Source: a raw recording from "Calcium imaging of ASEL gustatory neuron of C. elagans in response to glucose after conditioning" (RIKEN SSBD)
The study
Adult worms were kept overnight on NaCl-free plates with 100 mM glucose (conditioned) or without glucose (naive), then held in a microfluidic device while glucose at the nose was stepped down and back up. Groups are naive wild type (control), conditioned wild type and conditioned unc-13(e51), a mutant defective in synaptic transmission.

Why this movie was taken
It is one of several recordings from the naive wild-type control group. It shows the head of one adult with the FRET calcium indicator YC2.60 in ASEL. Three panels show the same field: CFP (left), YFP (middle) and YFP/CFP ratio (right), from blue (1.5 or less, lower calcium) to red (3.8 or more, higher calcium), with brightness following total fluorescence. Colour at dim edges or in autofluorescent tissue is not a calcium readout; movement and focus also change brightness. 241 frames, about 0.545 s apart, 0 to about 131 s; 0.4 µm per pixel. Glucose goes from 15 to 0 mM at about frame 101 (54 s) and back at about frame 201 (109 s); these switch frames are inferred. Background subtracted and smoothed; no motion, bleaching or bleed-through correction.

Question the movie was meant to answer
Does the ASEL calcium signal in a naive wild-type worm change when glucose is removed or returned, and if so, when and in which direction?

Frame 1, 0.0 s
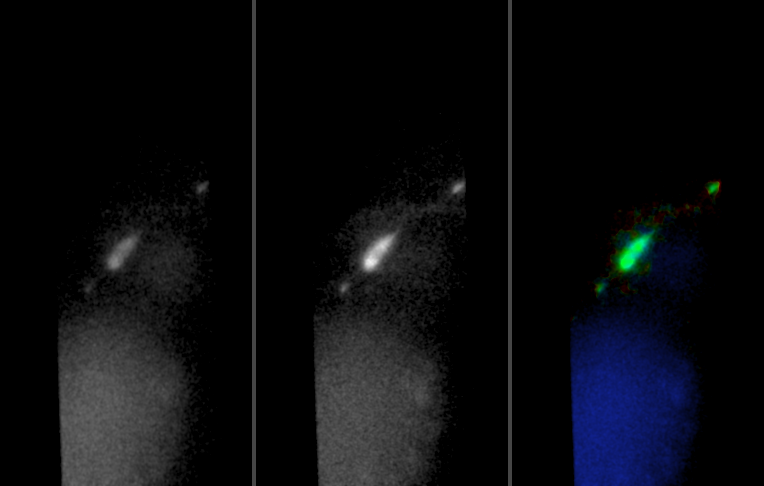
The cell being filmed is ASEL, the left member of the ASE taste-neuron pair. Its ciliated dendrite samples chemicals at the nose, and its axon synapses onto interneurons in the nerve ring. In other work, ASEL is excited mainly by rising NaCl: cGMP signalling opens TAX-2/TAX-4 channels, and the depolarization lets calcium in. YC2.60 reports that calcium because calcium-bound calmodulin folds onto its M13 peptide, which increases FRET and raises YFP while lowering CFP. The experiment asks whether losing and then regaining glucose changes calcium in a worm with no glucose conditioning, the baseline against which conditioned animals are compared.

At the start, glucose is presumably steady at 15 mM. ASEL's soma is the bright, tapered cell, and its ratio sits near mid-scale, well below the high-calcium end. That suggests a moderate resting level, though one frame cannot show that it is stable. A faint process leaves the tapered end toward a bright spot, probably part of the dendrite or axon, while the spot off the opposite end may be another piece of neurite; both are too small and dim for a firm reading. The broad, low-ratio tissue nearby is probably autofluorescent intestine, so its ratio says nothing about calcium.

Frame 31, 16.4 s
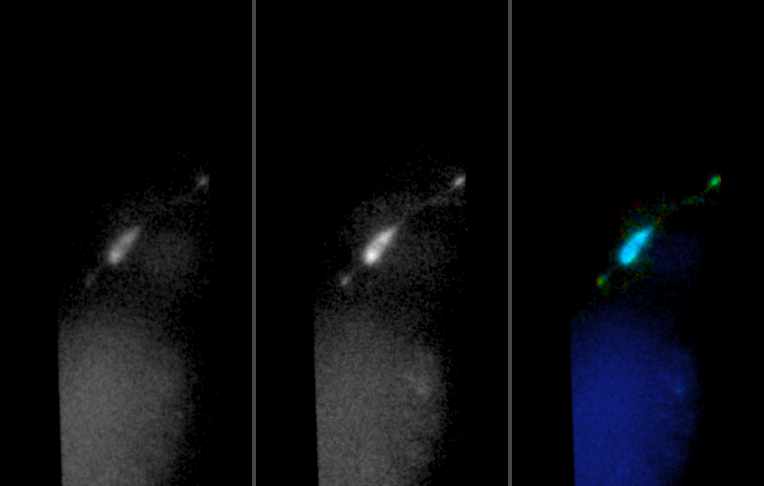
ASEL fires a calcium transient while glucose should still be steady at 15 mM, so a glucose step is unlikely to be the cause. The soma's ratio is near its starting level at 2.7 s, clearly higher by 5.5 s, then falls over about 10 s to below where it began. The processes on either side rise at about the same time, as expected if depolarization opens calcium channels through much of the cell. The slower fall probably combines calcium pumping and buffering with slow calcium release from high-affinity YC2.60.

The head shifts slightly around 2.7 s, but the nearby autofluorescent tissue keeps its low ratio and the soma's decline continues after the head settles, so motion alone is a poor explanation. The trigger is unknown: spontaneous activity, synaptic input, or a response to illumination or flow are all possible. The 0 s level now looks less like rest; calcium may already have been elevated. This unstable baseline matters when judging the glucose steps.

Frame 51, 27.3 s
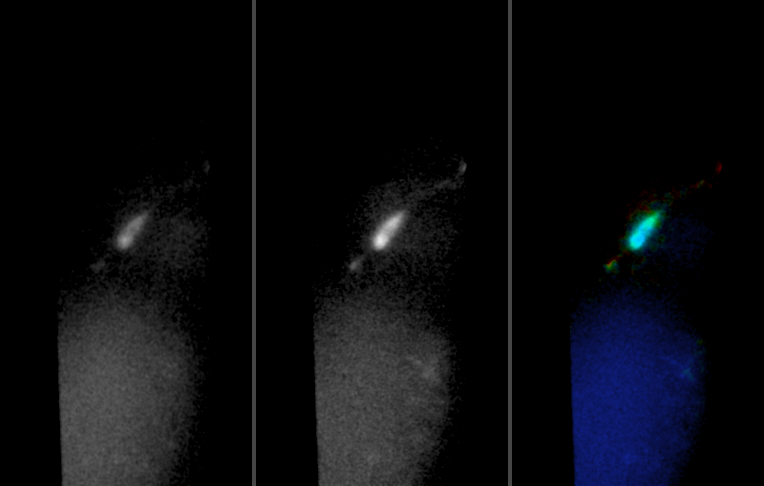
ASEL's calcium seems to keep fluctuating while glucose should still be at 15 mM. The soma's ratio stays near 2.0 through 18.0 s, climbs over about 2 s to 2.2 at 20.2 s, fairly evenly across the cell, then falls through 21.8 s and is back near its low level by 23.5 s. The soma barely moves during this rise and the interior of the autofluorescent tissue stays flat, so a brief transient, about a quarter the size of the first, is the likeliest reading. Its fall within a few seconds suggests short calcium entry followed by clearance, and shows that YC2.60 can report a drop on that timescale.

The ratio climbs again, by less, at 25.7 and 27.3 s, more at the tapered end. This may begin another rise, but the head shifts at the same time, so slight CFP/YFP misalignment could create the gradient. The processes are too dim now to confirm it. Repeated activity favours ongoing spontaneous or network-driven input over a one-off response to illumination, without proving it.

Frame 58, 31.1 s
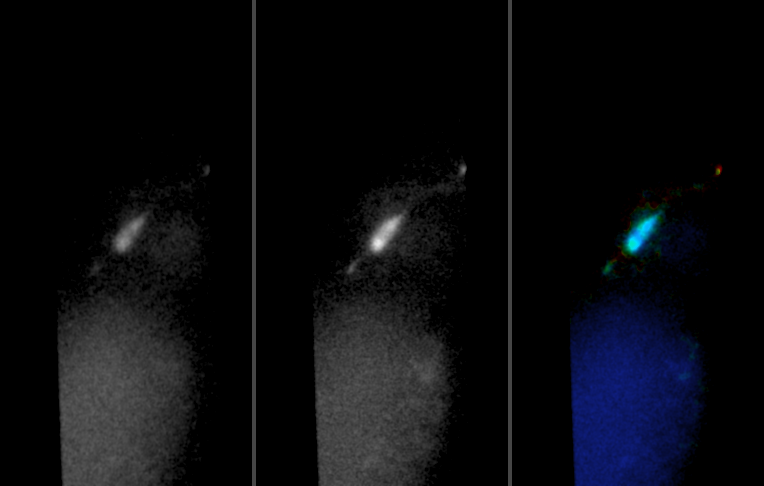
ASEL's small rise does not build into another large transient; calcium eases back to its low level while glucose should still be at 15 mM. The soma's ratio slips from about 2.1 at 27.3 s to about 2.0 by 31.1 s, gradually and with flicker nearly as large as the change itself. Calcium entry probably stopped early, leaving pumps and buffers to clear a modest load.

The head moves during the fall and then drifts back. The soma nevertheless has a slightly lower ratio at 31.1 s than at 27.3 s in nearly the same place, while the interior of the autofluorescent tissue stays flat, so position alone does not explain the drop. The end-to-end gradient comes and goes between frames, the blunt end sometimes reading higher, so it is weak evidence for local calcium entry. The spot beyond the dim process disappears and returns as the head shifts, and its high ratio is not a reliable calcium signal. The baseline now looks like a low level interrupted by rises of different sizes.

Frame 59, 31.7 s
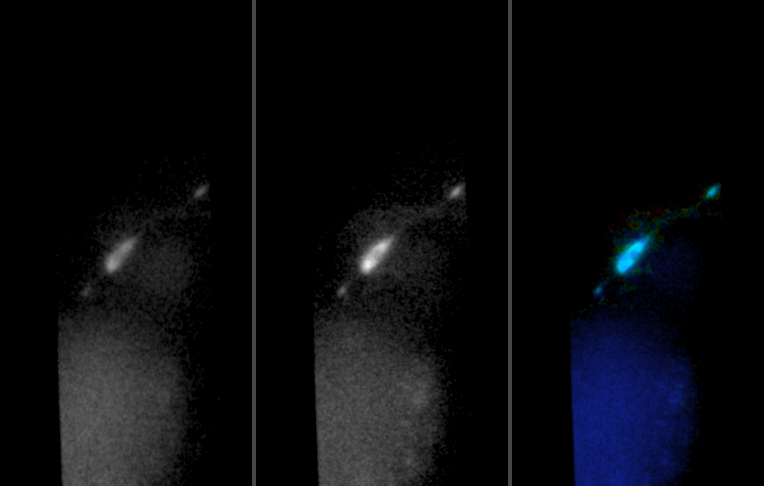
ASEL stays at its low calcium level while glucose should still be at 15 mM. The soma's ratio is slightly more even, and the small high patch at its blunt end has gone, but that difference is within the recent flicker and coincides with movement, so it is not evidence of further calcium clearance.

What changes is the worm's posture: the soma, both neurite spots and the autofluorescent tissue shift together by about half a soma length within one frame interval. Body-wall muscle contraction is probably responsible, though slippage in the channel could look the same. The soma's calcium does not rise with this shift, so movement does not reliably produce a calcium signal here.

The spot beyond the dim process is now clear in both CFP and YFP, with a ratio close to the soma's. This strengthens its identity as an ASEL neurite and suggests its high ratio at 31.1 s came from clipping at the field edge or channel misalignment, not local calcium.

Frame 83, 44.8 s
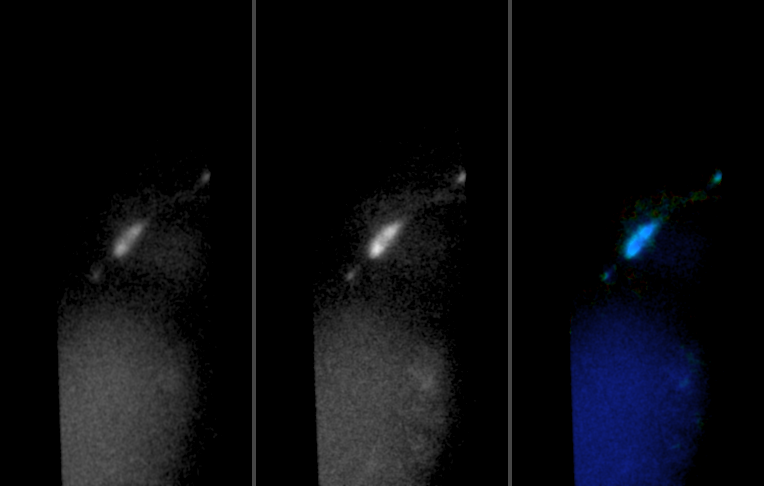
ASEL's calcium drifts down to about its lowest level so far, still before the inferred glucose step. The soma's ratio holds near 1.95 through 36.0 s, is lower by 38.2 s, and declines further to about 1.8 at 42.6 s, staying there at 44.8 s. No transient appears. Calcium entry has probably weakened, so pumps and exchangers settle the cell at a lower resting level. This decline is slower than the earlier drop within a few seconds, so the reporter's own kinetics probably do not set its pace.

The soma shifts with the head, but its ratio stays low across different positions. The interior of the autofluorescent tissue drifts very slightly upward rather than down, although small higher-ratio patches have begun to appear along one flank, so that tissue is only a partial control. Faster bleaching of YFP than CFP could contribute, but the plateau before 36 s fits poorly with steady bleaching alone. The neurite beyond the thin process also ends slightly lower; the one at the blunt end flickers too much to read.

Because calcium is already falling, a further slow fall after glucose removal would be weak evidence of a response; a sharp, time-locked change would be stronger.

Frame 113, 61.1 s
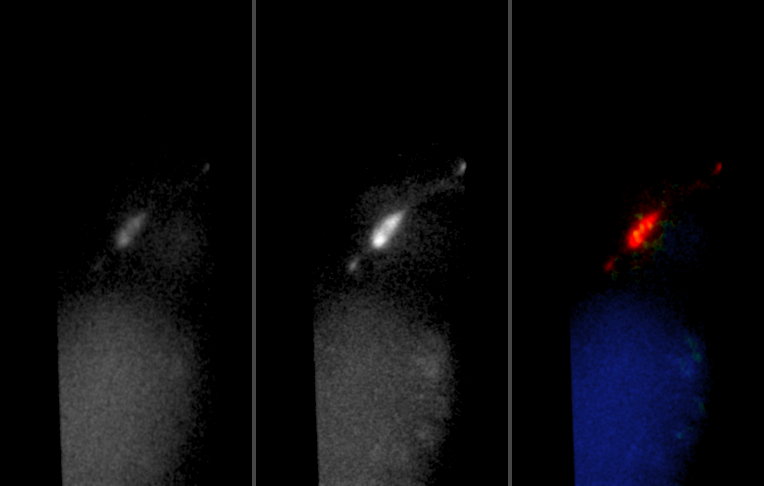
ASEL responds strongly at the inferred glucose removal. Calcium stays low up to the step, with only a slight lift at about 46–49 s; the soma's ratio is still 1.9 at 54.6 s, then reads 2.35 at 55.1 s and 3.1 at 55.7 s, and reaches its maximum of about 3.9 near 60 s. Half of the rise is over within about 1 s of the first detectable change. The colour scale clips at 3.8, so the ratio panel alone hides this maximum; by 61.1 s small patches of the soma are just below the ceiling. CFP dims while YFP brightens in the soma, as increased YC2.60 FRET predicts, and the interior of the autofluorescent tissue does not rise with it, so movement or bleaching is a poor explanation.

Both neurites rise in the same frame as the soma, at 55.1 s, but already read higher, and the tapered end is higher than the blunt end at 55.7 s. Thin processes may fill with calcium faster, but their dim CFP makes this order uncertain.

Glucose removal probably depolarizes ASEL and opens calcium channels, directly or through synaptic input; altered osmolarity or flow could also contribute. In ASEL's response to salt, ciliary depolarization recruits the L-type channel EGL-19 along the dendrite and soma (PMC6401061), and similar recruitment could give this abrupt rise. Earlier spontaneous activity leaves coincidence possible, but the abrupt onset at the expected time favours a step response.

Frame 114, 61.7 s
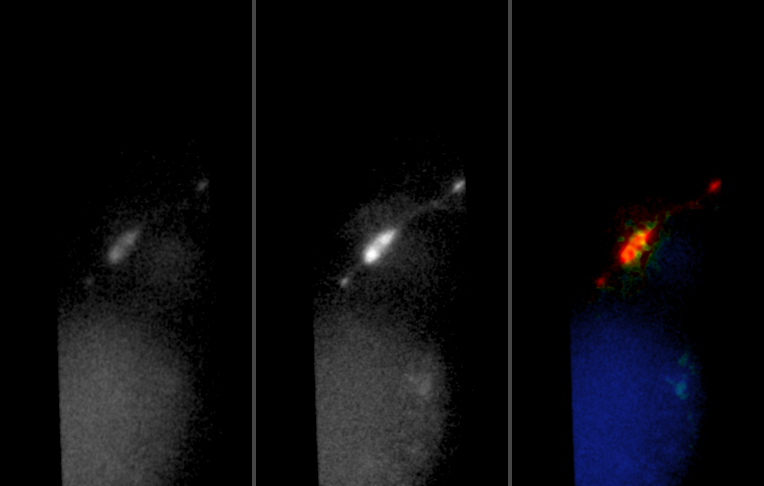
ASEL still holds high calcium several seconds after the inferred glucose removal, and a decline is starting. Both neurites stay at the top of the ratio scale, while the soma reads slightly lower, about 3.6 against 3.8 one frame earlier, mainly through its middle and along one flank. Calcium clearance beginning to outpace entry could do this, and the soma had already eased a little from its maximum near 60 s while the head was nearly still. However, the whole head shifts by nearly half a soma length within this one frame interval, and the lower ratio is lopsided across the cell's width, so CFP/YFP misalignment or refocusing probably exaggerates the drop. Body-wall muscle contraction is the probable cause of the shift.

The thin process now shows more clearly in YFP, running from the tapered end to the far spot, which strengthens its identity as an ASEL neurite.

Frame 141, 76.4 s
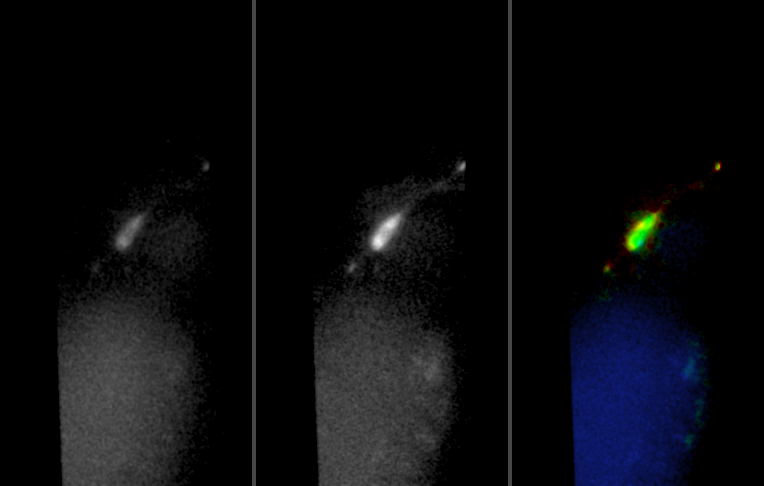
ASEL's calcium falls from its peak while glucose should still be absent, so the peak response to removal is transient. The soma's ratio drops fairly steadily from 3.6 at 61.7 s to about 2.7 at 74.2 s, near mid-scale, then shows no further fall by 76.4 s. Both neurites also fall overall, though less smoothly. The far one's higher ratio at 76.4 s is doubtful because it is small and at the field edge.

Calcium entry has probably weakened through sensory adaptation, channel inactivation or fading synaptic input, letting pumps and exchangers catch up; slow calcium release from YC2.60 may stretch the decline. The soma falls while the head is fairly still and the interior of the autofluorescent tissue does not fall with it, so motion does not explain it; patches along that tissue's flank are slowly reading higher, which makes it only a partial control. The lopsided ratio at 74.2 and 76.4 s follows head movement and may be misalignment. Calcium is well above its low pre-step level of about 1.9, with some two-fifths of the rise still present, so part of the response may persist without glucose. This sustained fall makes the dip at 61.7 s more plausible as the start of decline.

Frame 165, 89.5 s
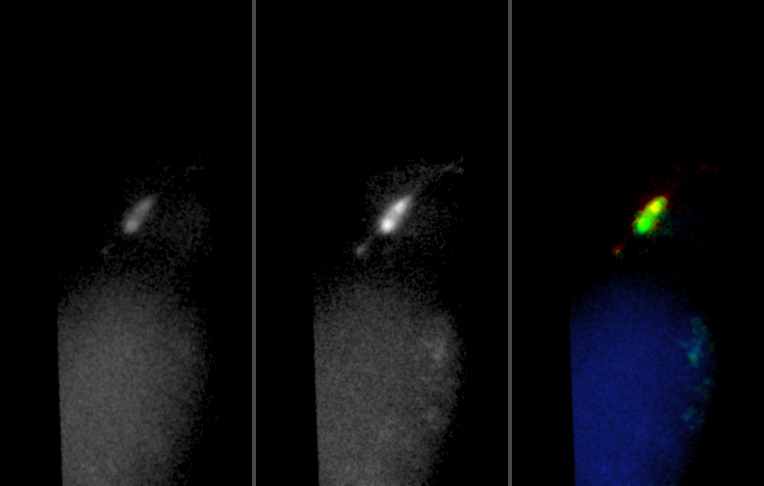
ASEL clears more of the large transient, though not all of it, before calcium rises again while glucose should still be absent. The soma's ratio changes little through 78.6 s, then falls from 2.7 at 80.8 s to about 2.3 at 85.2 s, still above the 1.9 seen before removal. It then climbs to 2.7 by 87.3 s and 2.9 by 89.5 s, most at the tapered end. The blunt-end neurite follows the same fall and rise, and the soma's CFP dims while YFP brightens, so renewed calcium entry is the likeliest reading.

The head shifts between 83.0 and 85.2 s, but the steep rise comes afterwards with only small movement, and the interior of the autofluorescent tissue stays near its level. The end-to-end gradient at 89.5 s could still be misalignment. The far neurite has largely left view.

With no known step here, this rise could be the same spontaneous or network-driven activity seen before removal, or renewed drive from the continuing absence of glucose in a cell that never returned to rest. It stands only about half as high above the pre-step level as the post-removal peak, and is slower, so that response still stands out.

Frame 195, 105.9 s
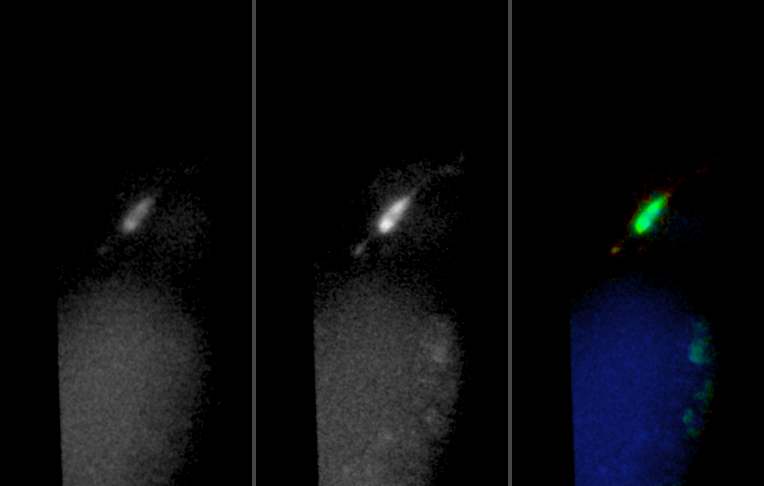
ASEL's second rise stops well short of the post-removal peak, and the cell then settles at an intermediate calcium level while glucose should still be absent. The soma's ratio stays near 2.9 through 92.2 s, drops to about 2.5 by 94–95 s, recovers to 2.6–2.8 until about 100 s, and drifts to about 2.4–2.5 by 103.2 s, with little net change at 105.9 s. That is slightly below mid-scale but clearly above the 1.9 held before removal. Pumps and exchangers have probably removed part of the load while calcium entry continues in small bursts. The head moves only slightly and the interior of the autofluorescent tissue stays near its level, so the elevated, uneven level is probably real. The blunt-end neurite also falls early, but is too dim to interpret its higher ratio at 105.9 s.

The end-to-end gradient at 89.5 s does not persist at 92.2 s, which weakens local calcium entry as its cause.

The fluctuations, without a known step, could be spontaneous or network-driven, but the failure to return to rest suggests that missing glucose keeps ASEL partly active. With calcium still raised just before the inferred glucose return, either a rise or a fall could show.

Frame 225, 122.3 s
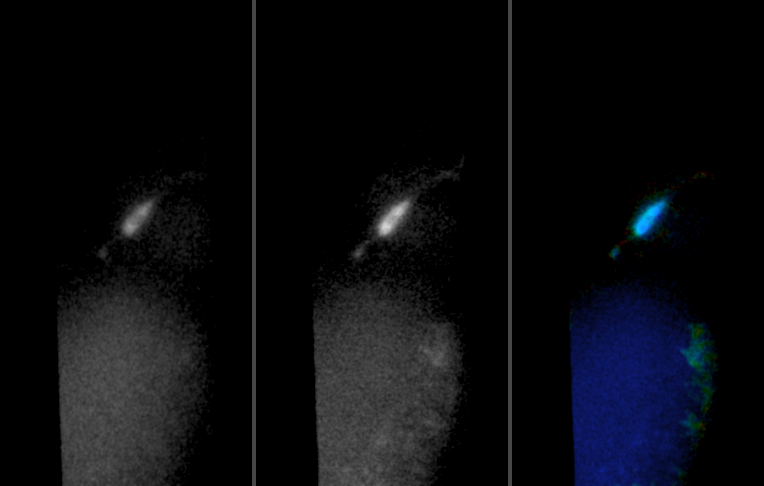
ASEL's calcium falls after the inferred glucose return, in the direction opposite to the removal response. The soma's ratio climbs from about 2.5 at 105.9 s to about 2.8 at 109.2 s, then turns down within about a second of the switch. The fall is continuous, at about 0.08 ratio units per second: 2.6 by 111.3 s, 2.2 by about 115 s and 1.9 by 122.3 s, the level held before removal. The blunt-end neurite also falls, and the soma's YFP dims while CFP brightens, as loss of FRET predicts. The head drifts a little early on and is nearly back where it was at 105.9 s by the end, and the interior of the autofluorescent tissue does not fall, so motion is a poor explanation.

Returning glucose may reduce depolarization, directly or through synaptic input, so that pumps outpace calcium entry. A cell switched off this way should decline at once, as seen. But similar falls, equally fast or faster, occurred without a step, and calcium was rising just before this one, so the natural end of a small spontaneous rise remains possible.

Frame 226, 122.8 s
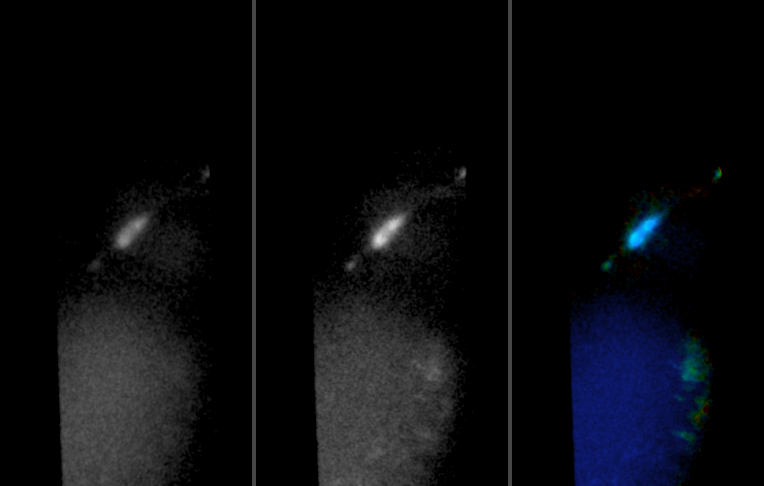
ASEL stays at its low calcium level about 14 s after the inferred glucose return. The soma's ratio is essentially unchanged and still fairly even from end to end, so any calcium still entering is probably matched by pumping and buffering. This extends the post-return fall by only one frame, and does not help separate a glucose response from spontaneous decay.

The worm's head moves instead: soma, neurites and autofluorescent tissue shift together by about a third of a soma length, probably through body-wall muscle contraction, though slippage in the channel is possible. The soma's low ratio survives this shift, which supports a real low calcium level rather than one set by position.

The blunt-end neurite reads slightly higher, and the far neurite comes back into view with a mixed, higher ratio. Both are dim, and the far one sits at the field edge, so misalignment during movement is likelier than local calcium entry.

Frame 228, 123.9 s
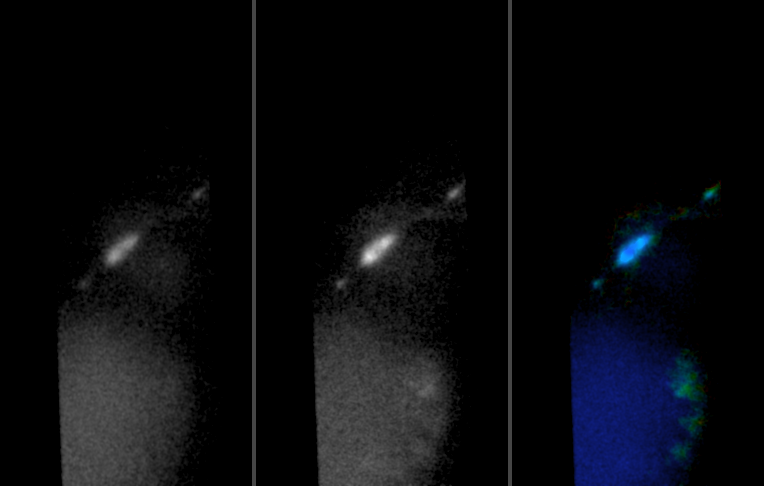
ASEL's calcium stays low about 15 s after the inferred glucose return, and may be edging lower still. The soma's ratio steps down slightly at 123.4 and again at 123.9 s, most in its middle, and both neurites also read lower by the end. A cell-wide fall would fit little calcium entry, with pumps and exchangers clearing what remains. The change is small, though, and the head is moving throughout, so the lower patch inside the soma could equally come from CFP/YFP misalignment or refocusing.

The neurites' higher ratios at 122.8 s do not last, which further weakens local calcium entry there as an explanation.

The soma, neurites and autofluorescent tissue keep shifting together, by nearly half a soma length over two frame intervals. The worm is probably pulling its head back with body-wall muscle, though passive slippage is possible. ASEL shows no calcium rise with this movement, so nothing here opposes the post-return fall, but spontaneous decay remains an alternative.

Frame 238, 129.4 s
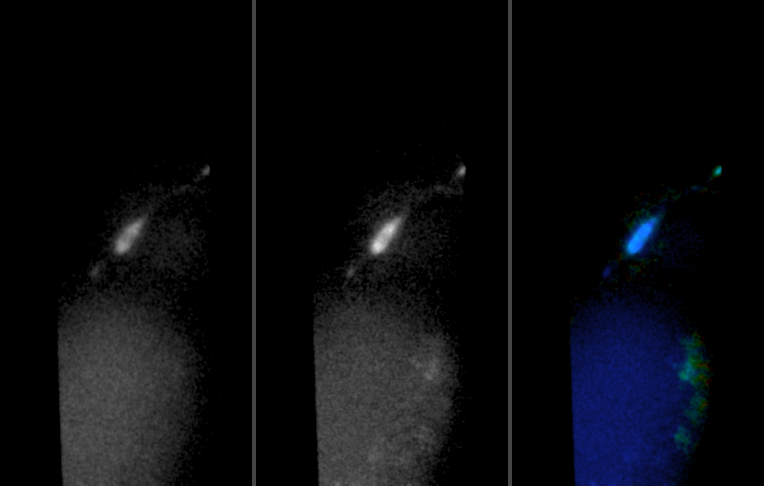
ASEL holds its low calcium level to about 20 s after the inferred glucose return, with no rebound. The soma's ratio settles from about 1.8 to 1.75 by 125–126 s, slightly below its level before removal, and then stays flat to 129.4 s. Calcium entry is probably small and balanced by pumps and exchangers.

The head drifts a little further until about 125.5 s, then reverses, and the soma tilts as it returns. Body-wall muscle bending the head is likely, though passive slippage is possible. The soma's ratio stays low throughout these changes of position, so posture does not explain the low calcium. The interior of the autofluorescent tissue keeps a low ratio, while patches along its flank read higher than earlier in the recording, a change opposite to the soma's. At 129.4 s the neurites diverge, the blunt-end one reading lower and the far one higher, but one is dim and the other sits at the field edge, so neither is reliable.

In this worm, glucose removal is followed by a strong rise that only partly decays, and return by a prompt fall to a sustained low. Spontaneous activity makes the return effect, especially, tentative.

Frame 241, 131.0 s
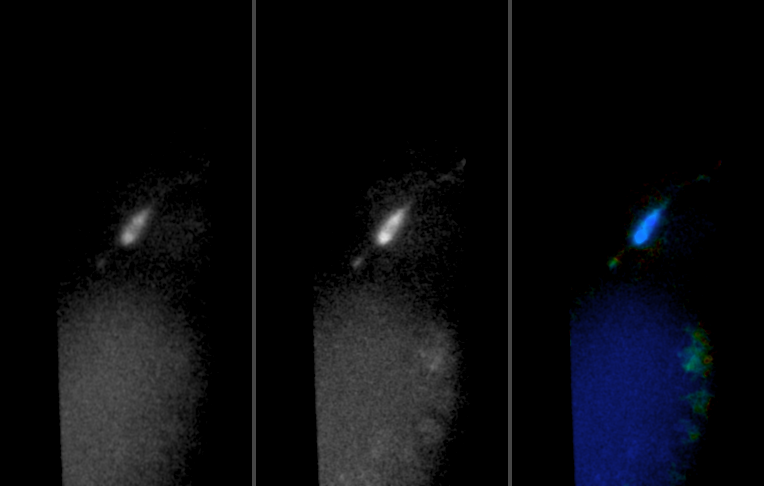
ASEL ends the recording at its low calcium level, about 22 s after the inferred glucose return. The soma's ratio holds from 129.4 to 131.0 s, with only a slightly lower strip along one flank at the end. That is within recent flicker and comes as the head moves, so it shows no further clearance. Calcium entry is probably still small and matched by pumps and exchangers.

The blunt-end neurite reads higher only in the last frame. A local calcium rise is possible, but the neurite is very dim in CFP and the soma does not follow, so noise or misalignment is likelier. The far neurite fades as the head carries it to the field edge. Soma and neurites shift together by about a third of a soma length, probably through body-wall muscle, without a soma calcium rise.

The low level has outlasted the return by several seconds, but the earlier quiet stretch before removal lasted comparably long. This persistence therefore cannot distinguish suppression by glucose from a pause in spontaneous activity; other naive worms would be needed.

